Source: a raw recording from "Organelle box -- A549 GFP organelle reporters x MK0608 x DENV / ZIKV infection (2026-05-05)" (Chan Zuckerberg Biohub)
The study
Live A549 human lung adenocarcinoma cells carry one GFP organelle marker and one mCherry virus reporter. They are filmed with or without dengue or Zika virus, in DMSO (vehicle) or MK0608, an inhibitor of viral genome replication.

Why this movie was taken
It is one of 15 fields of the Zika virus plus DMSO well with this marker; uninfected wells with DMSO or 30 µM MK-0608 were also filmed. Nobody chose it for what it shows. Top left: GFP-SEC61B (endoplasmic reticulum), a maximum projection that may not span the whole cell depth. Top right: label-free phase, one plane. Bottom left: mCherry pAL17, a ZIKV translocation sensor; from general knowledge, not the record, such sensors are anchored in the ER and move into the nucleus once the viral protease cuts them. Bottom right: merge, GFP green, mCherry magenta. Spinning-disk confocal, 0.353 µm per pixel, gamma 0.7, fixed contrast; bright parts can saturate. Four frames at 0, 6, 12 and 18 h after the first frame; filming began a few hours after virus was added, dose not given. Cells can move, divide or detach unseen between frames. Bleaching, drift and focus are uncorrected.

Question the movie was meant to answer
In a Zika-infected well without antiviral, do the ER marker, the virus sensor and cell shape change over 18 h, and if so, in which cells and when?

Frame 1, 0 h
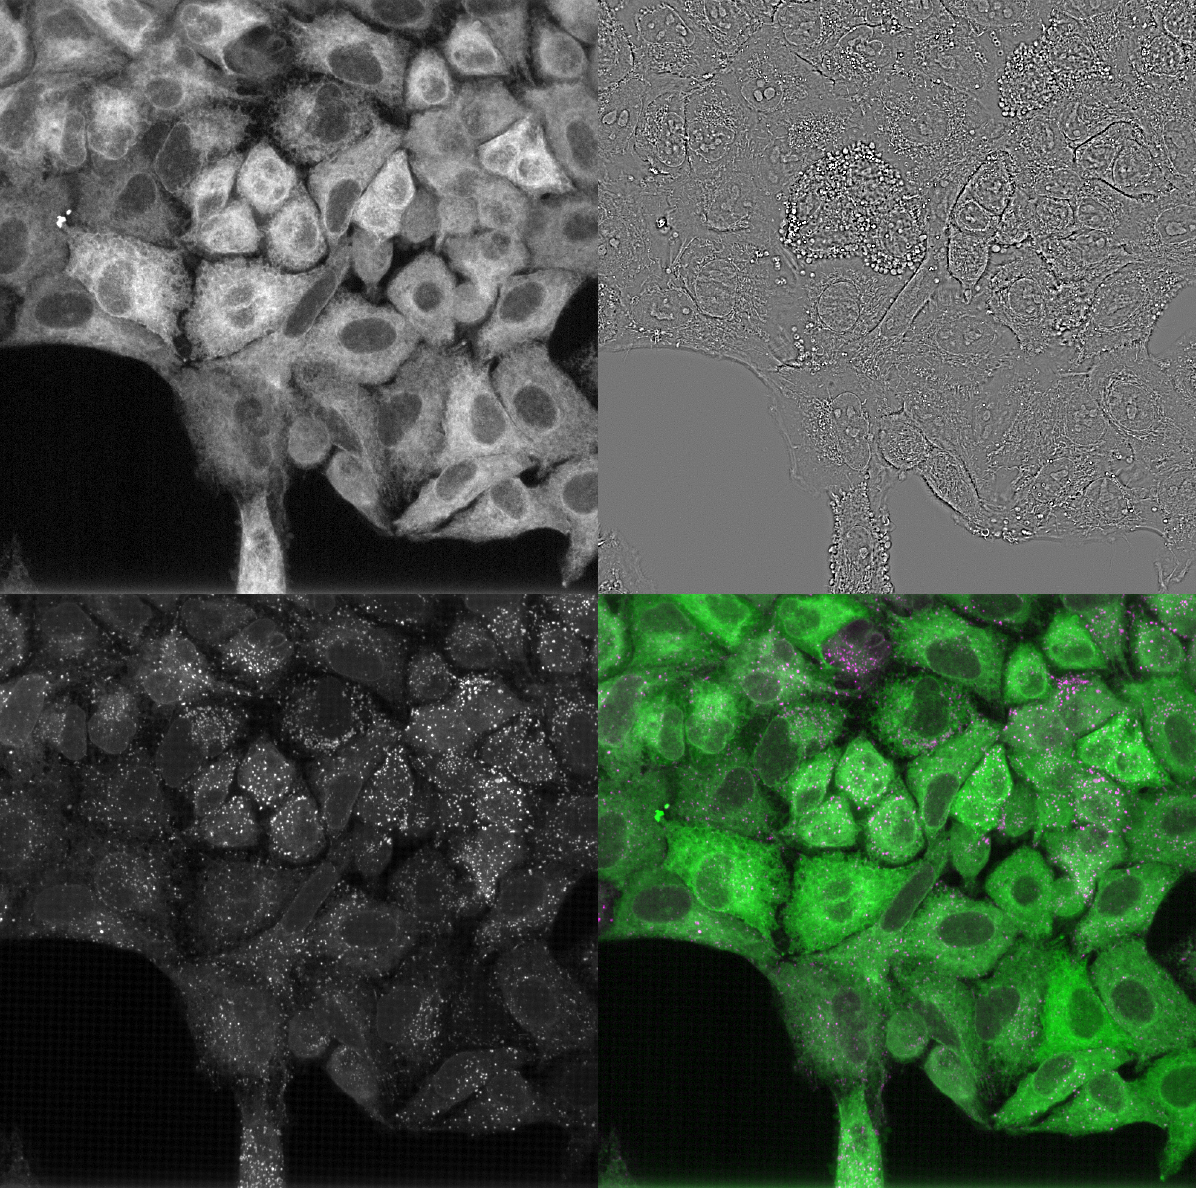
These A549 cells, an epithelial line from a lung tumour, form a patchy sheet with free edges. Their endoplasmic reticulum (ER) is a continuous membrane system of nuclear envelope, sheets and tubules. SEC61B belongs to its protein-translocation channel, through which nascent secretory and membrane proteins enter the ER. Zika virus is known to translate its polyprotein at this membrane and remodel it into replication compartments. The viral NS2B-NS3 protease should also cut the ER-anchored sensor, freeing mCherry to enter the nucleus. With only vehicle present, nothing blocks genome replication, so the test is which cells show these changes, and when.

At this point the ER looks largely intact: SEC61B forms a fine mesh out to the cell margins and rims dark nuclei, without an obvious large juxtanuclear mass. Its level differs between cells, probably through uneven expression and cell thickness. The sensor gives a dim cytoplasmic signal plus many puncta, perhaps lysosomal or aggregated mCherry, and no nucleus is clearly filled, so protease activity is not yet evident. That does not mean the cells are uninfected, because early infection could be silent here. A compact group packed with refractile granules, possibly lipid droplets or lamellar-body-like vesicles, already differs from its flat neighbours, but granularity alone does not identify infection.

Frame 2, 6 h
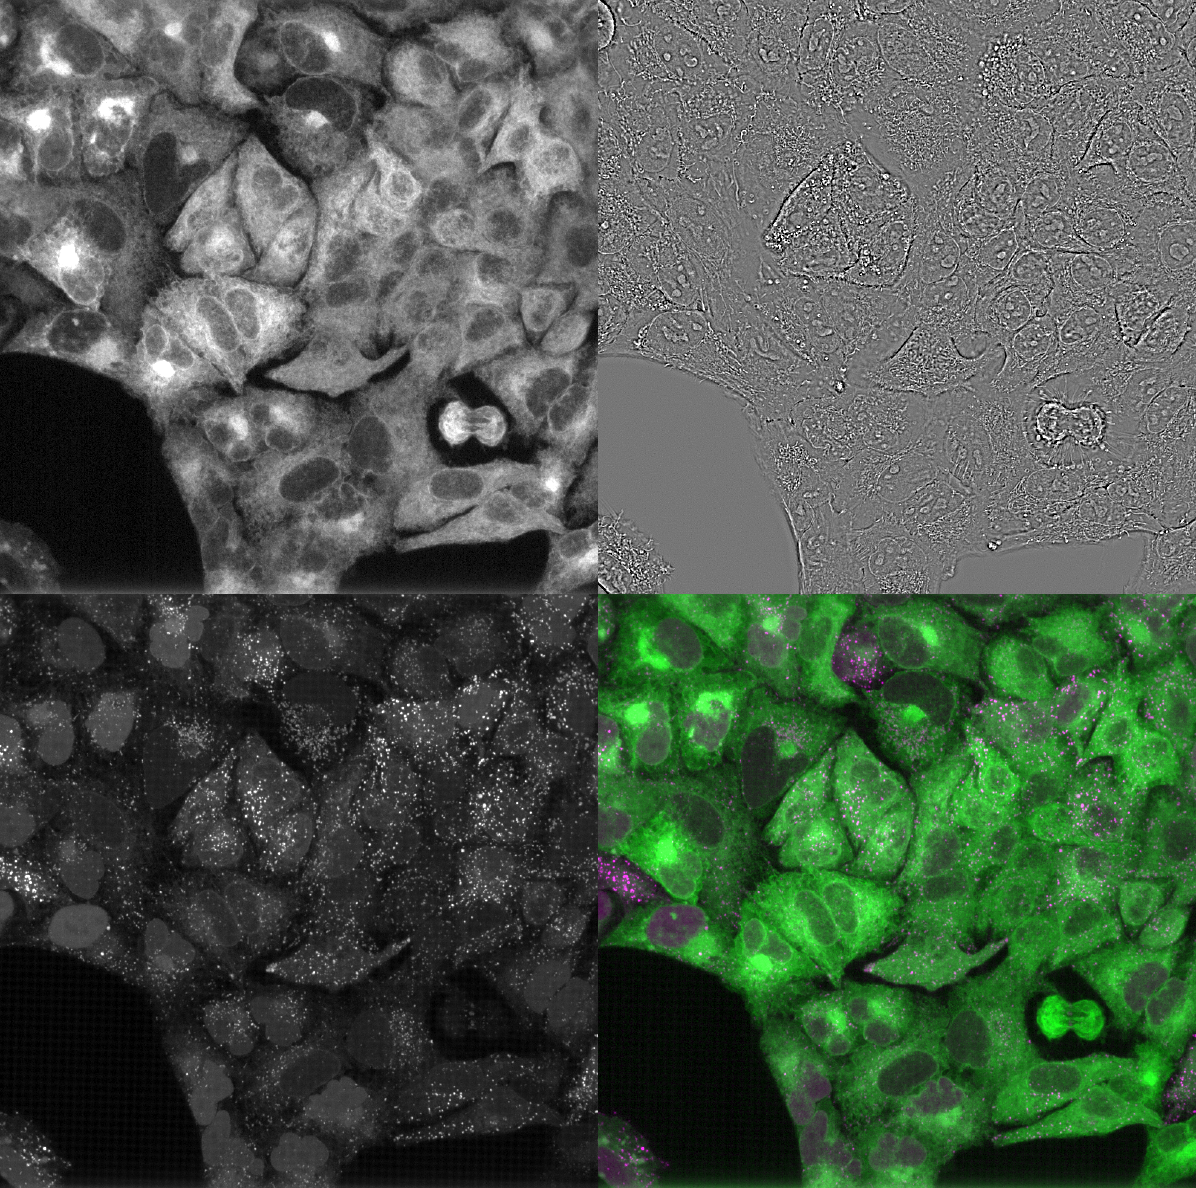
Viral protein production has probably become detectable in a subset of cells, unevenly across the sheet. Toward the left and lower free edges, several cells now have nuclei evenly but moderately filled with mCherry, as expected if NS2B-NS3 has cut the sensor off the ER. Many cells in these areas also gather SEC61B into a dense mass beside the nucleus, while a thinner network persists outside it. Some nuclei are already indented or lobed next to the mass, notably along the lower edge. This fits ER being drawn into flavivirus replication and assembly zones, although SEC61B marks the membrane, not viral RNA.

The two readouts do not match perfectly: an upper cell has a juxtanuclear mass but a dim nucleus. Its cytoplasmic sensor is also dim, so low sensor expression is the simplest reading, with later cleavage or non-viral ER clustering still possible. Six-hour sampling cannot order the two changes.

Much of the right side keeps a reticular ER without large masses, and one rounded cell there is cleaving in two, so the sheet is still proliferating. The granule-packed group has already flattened and lost many of its refractile granules. Its nuclei stand only slightly above a bright, punctate cytoplasm, so neither the earlier granularity nor the flattening identifies infection.

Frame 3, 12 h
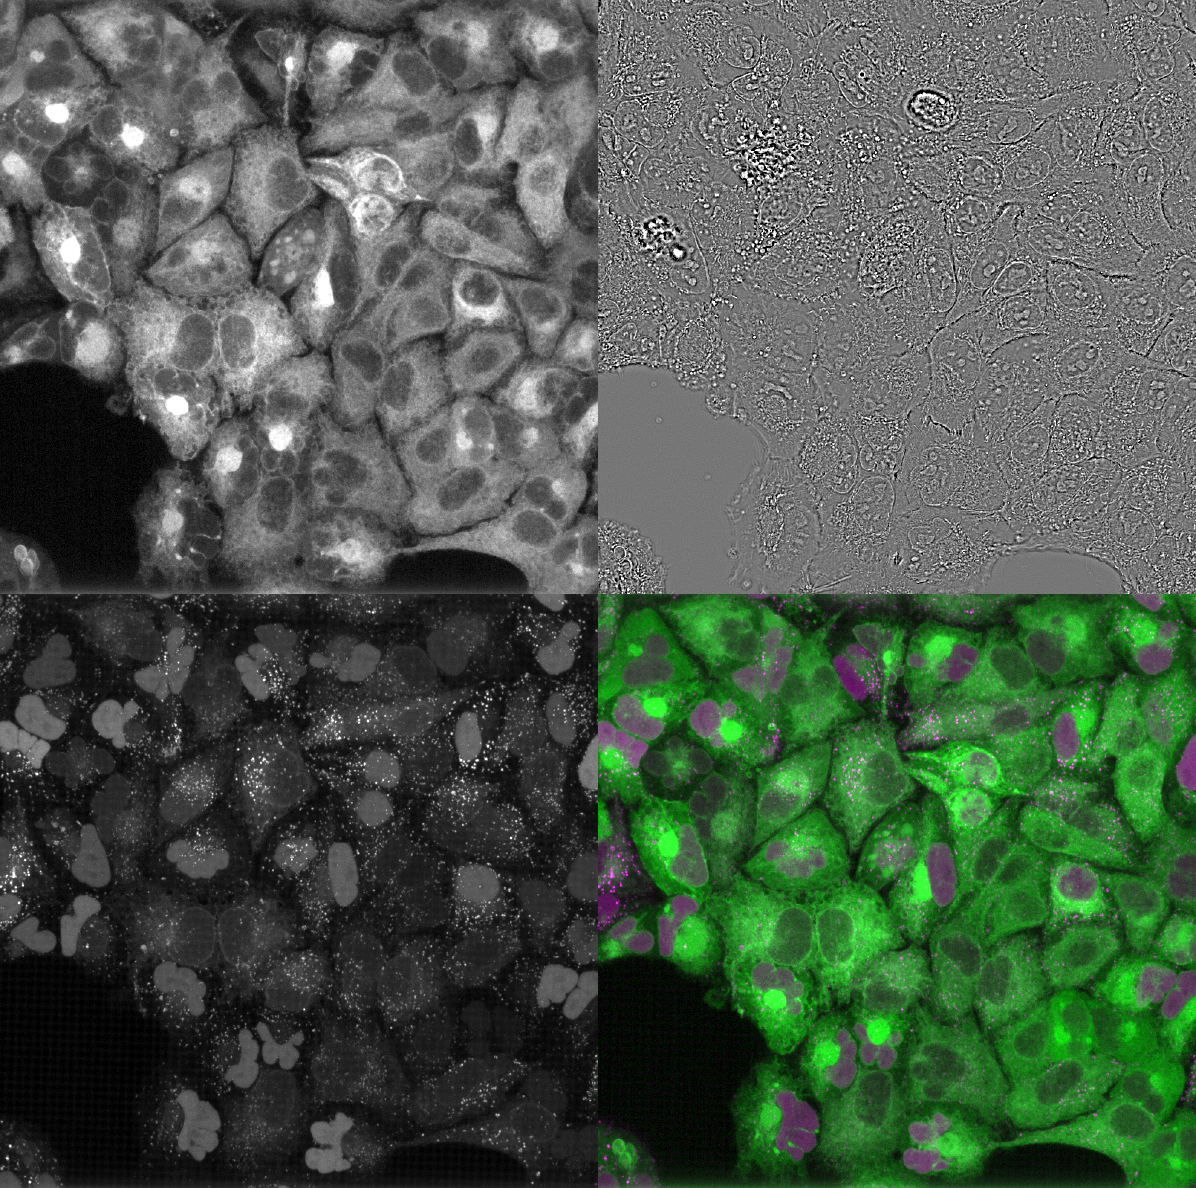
Infection has probably advanced in the cells on the left and along the lower edge, and it is now detectable in more of the sheet. This interval brings the first strong rise in nuclear mCherry: by intensity, about a quarter of the measurable nuclei now exceed twice their cytoplasm, including scattered ones toward the right and the paired cells with very bright ER. Cleaved sensor is therefore accumulating. Later-onset cells could be slower primary infections or a second round.

In most of these cells SEC61B is packed into a compact mass beside the nucleus, leaving a thinner peripheral network, and many nuclei are lobed or wrapped around it. Multilobed nuclei also occur in uninfected wells of this line, so the wrapping around an ER mass is more telling than lobing alone. In other work, Zika factories sit inside vimentin and microtubule cages (PMC11891074) and modified ER gathers at the microtubule-organizing centre of A549 cells (PMC13288479), but another study saw Zika ER clusters converge without needing microtubules or actin (PMC10754076). The ER is probably gathered rather than simply overproduced, by a mechanism this movie does not show.

Two closely apposed cells keep reticular ER and dim nuclei while the neighbour below has a dense mass and a filled, indented nucleus, so contact alone has not synchronised them. In and beside the formerly granular group, some nuclei are now filled, and one such cell holds several separate SEC61B globules instead of a single mass. Refractile rounded bodies also appear over the sheet, probably dead cells or debris. Most cells remain attached.

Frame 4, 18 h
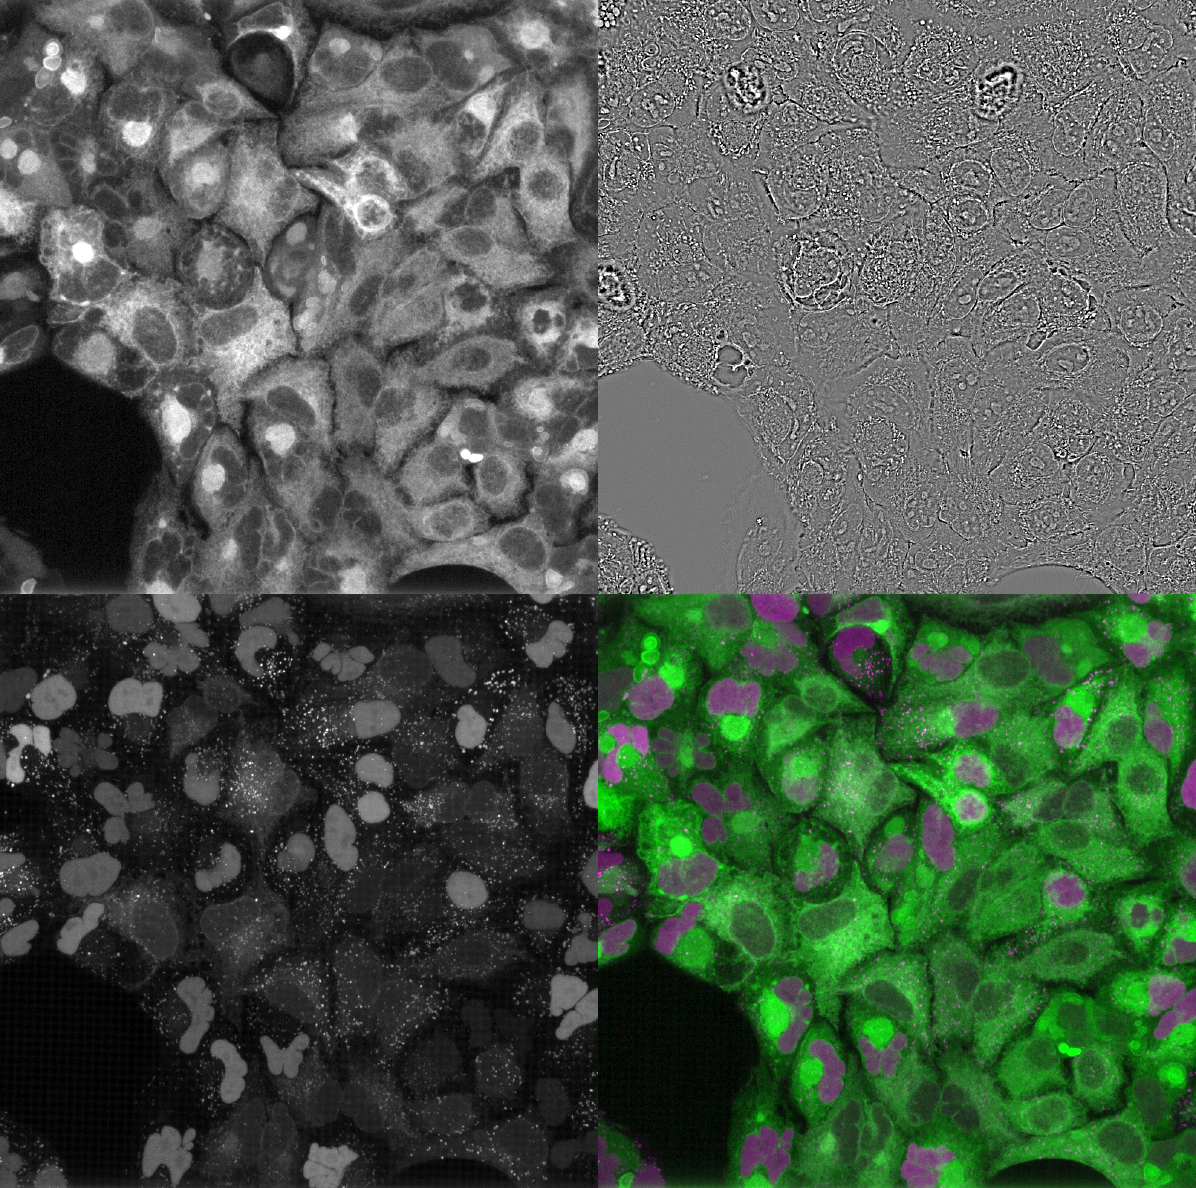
Infection has probably become detectable in still more cells without collapsing the sheet. Additional mCherry-filled nuclei appear across the top and centre, including a neighbour just above the paired bright-ER cells. In that pair, which was already positive, nuclear signal has risen about two- to threefold, so cleaved sensor is still accumulating. Cells along the free edge keep their dense SEC61B mass, with the nucleus curved or lobed around it, so this arrangement looks like a lasting state rather than a brief step before death.

Damage may be starting in a few cells. A left-central cell that was polygonal with a finer ER and an already filled nucleus is now rounded, with a central ER clump, coarse ER fragments and sharply outlined compartments in phase, perhaps reflecting late-infection vacuolation or stress. Several cells contain discrete SEC61B globules or ring-like bodies, and refractile rounded bodies, probably dead cells or debris, still lie over the sheet. Most cells stay attached.

The readouts have moved closer together in one cell: an upper-left multilobed nucleus that was faint is still dimmer than its neighbours, but now stands several-fold above its very dim cytoplasm. That fits cleavage of a poorly expressed sensor better than absence of protease. Many cells in the right-central region keep reticular ER and dim nuclei, including the closely apposed pair, and could be uninfected or early.

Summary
Zika translates its polyprotein at the ER, where SEC61B marks the membrane. NS2B-NS3 should then cut the ER-anchored sensor, so nuclear mCherry reports viral protease activity. At 0 h, most A549 cells had a reticular ER and no clearly filled nucleus. By 6 h, some cells, mainly toward the left and lower edges, had moderately mCherry-positive nuclei, and many cells there had a SEC61B mass beside the nucleus, a few with the nucleus already indented or lobed. By 12 h, nuclear signal had risen strongly and reached scattered cells on the right; about a quarter of measurable nuclei exceeded twice their cytoplasm, and many wrapped around the mass. By 18 h, about a third did, while many right-central cells still looked reticular and dim. ER was probably gathered into replication and assembly zones, and cells became positive at different times. At 12 and 18 h some cells carried SEC61B globules and refractile rounded bodies, probably dead cells or debris, lay over the sheet; by 18 h at least one attached cell was rounded with coarse ER. Most stayed attached.

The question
Yes for the ER and the sensor, in a subset of cells: neither change is evident at 0 h, both appear by 6 h, and both are more widespread at 12 and 18 h. Another field of this well shows the same changes. Two uninfected vehicle fields and one uninfected MK-0608 field show neither dense juxtanuclear ER masses nor filled nuclei over the same 18 h, which supports attributing them to infection. Multilobed nuclei and sensor puncta do occur in those uninfected wells, so neither identifies infection alone. Whole-cell shape changes less: obvious rounding is limited to a few cells, and the granule-packed group simply flattened by 6 h. Six-hour gaps prevent secure tracking, so the movie cannot order ER clustering and sensor cleavage or separate slow primary infection from spread. Dependence on genome replication would need infected cells in MK-0608, and dim cells are not proven uninfected.

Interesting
1. An upper cell at 6 h has an ER mass but a dim nucleus, and its whole sensor signal is low. An upper-left multilobed nucleus, faint at 12 h, is by 18 h several-fold above its cytoplasm. Low sensor expression probably explains part of the mismatch, though ER reorganisation may still precede detectable cleavage. Test with 15–30 min imaging and nuclear-to-cytoplasmic ratios, then NS3 and dsRNA staining of the same cells.

2. Nuclei curve or lobe around compact ER, as if pressed or pulled by it. The association is strong; causation is uncertain, because uninfected A549 nuclei are often lobed too. Elsewhere modified ER collects at the microtubule-organizing centre (PMC13288479), yet Zika ER clusters also converged when microtubules or actin were disrupted (PMC10754076). Test by perturbing microtubules or dynein after infection, while staining lamin and tubulin, with uninfected controls.

3. Cells covered about 81% of the field at 0 h, 87% at 6 h and 90% at 12 h, narrowing the gaps while edge cells became positive. Uninfected sheets gained at least as much area, so ordinary spreading and division suffice; whether positive cells still contribute is unknown. Test by tracking labelled nuclei through gap closure with and without virus.

